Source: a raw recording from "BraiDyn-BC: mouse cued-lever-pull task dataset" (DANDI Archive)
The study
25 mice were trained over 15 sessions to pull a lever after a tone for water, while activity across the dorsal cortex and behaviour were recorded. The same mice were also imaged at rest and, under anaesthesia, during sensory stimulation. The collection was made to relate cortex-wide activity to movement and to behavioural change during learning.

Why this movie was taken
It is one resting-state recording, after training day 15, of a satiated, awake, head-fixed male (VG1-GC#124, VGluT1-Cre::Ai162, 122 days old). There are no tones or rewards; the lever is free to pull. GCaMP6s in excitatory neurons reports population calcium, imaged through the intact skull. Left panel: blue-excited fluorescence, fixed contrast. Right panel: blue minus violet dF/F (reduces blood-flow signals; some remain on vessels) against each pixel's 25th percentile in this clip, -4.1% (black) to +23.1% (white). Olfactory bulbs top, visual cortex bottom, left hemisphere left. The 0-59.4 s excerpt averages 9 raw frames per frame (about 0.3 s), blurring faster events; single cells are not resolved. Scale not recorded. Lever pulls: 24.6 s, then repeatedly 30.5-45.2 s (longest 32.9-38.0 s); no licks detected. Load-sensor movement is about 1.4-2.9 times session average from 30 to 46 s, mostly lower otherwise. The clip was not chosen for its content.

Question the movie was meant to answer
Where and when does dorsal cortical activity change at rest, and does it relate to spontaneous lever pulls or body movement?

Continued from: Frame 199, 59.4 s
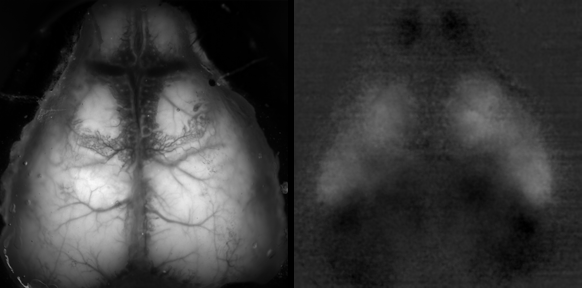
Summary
Excitatory neurons across dorsal cortex are linked by thalamic loops, long-range axons and the corpus callosum; here their GCaMP6s signal moved mostly in mirror-image regional patterns that changed within about a second. From 0 to 21 s, brief frontal-lateral sensorimotor events (2.7, 3.9, 14.7 s) were interspersed with medial-posterior patterns and a deep lull. A broad activation at 21.9-22.2 s collapsed within a second. Parietal activity rose from 23.7 s, before the 24.6 s pull, and visual activity peaked just after it. During the 30.5-45.2 s bout, parietal-somatosensory cortex was persistently active at about 16%, strongest at 33.0 s and again on the right at 37.8 s, while medial frontal cortex stayed near 5% and anterolateral frontal cortex near reference. After pulling, somatosensory activity halved by 46.8 s and visual activity lingered. A visual peak at 50.7 s and broad activation at 53.1-53.4 s followed without pulls. By 59.4 s, frontal-to-lateral arcs were active while posterior areas and bulbs were low. Sensory feedback, arousal and spontaneous thalamocortical drive are plausible causes.

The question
The movie answers where and when clearly at regional scale, but the link to behaviour only partly. Sustained parietal-somatosensory activity accompanied the movement-rich pulling bout and faded after it. Outside the bout, though, parietal, frontal and visual signals did not follow the load sensor (correlations about zero or slightly negative): the broad activations at 21.9 and 53.4 s came at about 0.4 of average movement, and the 50.7 s visual peak at 0.1. This may reflect the narrow range of movement here, since parietal activity did follow the load sensor in three other recordings from this dataset. The bulbs followed it even outside the bout. One isolated pull and one bout cannot establish timing or cause, and pulling overlaps with body movement. Averaging, slow GCaMP6s and residual blood signal limit the order of events; a field-wide correction step at 16.8 s makes small levels before and after it hard to compare. Unmeasured whisking, sniffing and pupil-linked arousal remain alternatives.

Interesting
1. Frontal motor areas rise only a few percent during pulling, while parietal cortex rises about 16%. Training is unlikely to be the reason: the same mouse at rest on training day 1 showed the same contrast (about 13% parietal, 3% or less frontal), whereas in another mouse frontal cortex rose as much as parietal cortex. Posture, sparse frontal firing or the optics of this skull may matter. I am fairly sure of the pattern, unsure of the cause. Pull-aligned averages across sessions and mice, cellular imaging and frontal silencing would test it.

2. Broad activations end in an order. Frontal cortex falls first both times, but near 22.5 s the retrosplenial strips fall with it and somatosensory cortex last, whereas from 53.4 s the retreat runs from frontal through retrosplenial to visual and parietal cortex. Sequential loss of excitation or thalamic drive could do this. Confidence is low to moderate, with two examples and steps near the time resolution. Full-rate phase maps, more events and a calcium-insensitive fluorophore control would help.

3. The bulbs are sometimes active as cortex falls (26.1, 54.9 s), and drop below reference during several frontal-lateral events (2.7, 3.9, 14.7, 59.4 s), yet rise with cortex at 31.2 s. They follow the load sensor here and in the three other recordings, as expected if sniffing accompanies movement. I am moderately sure of the relation, but not of sniffing. Recording respiration and pupil under controlled odour would test this.

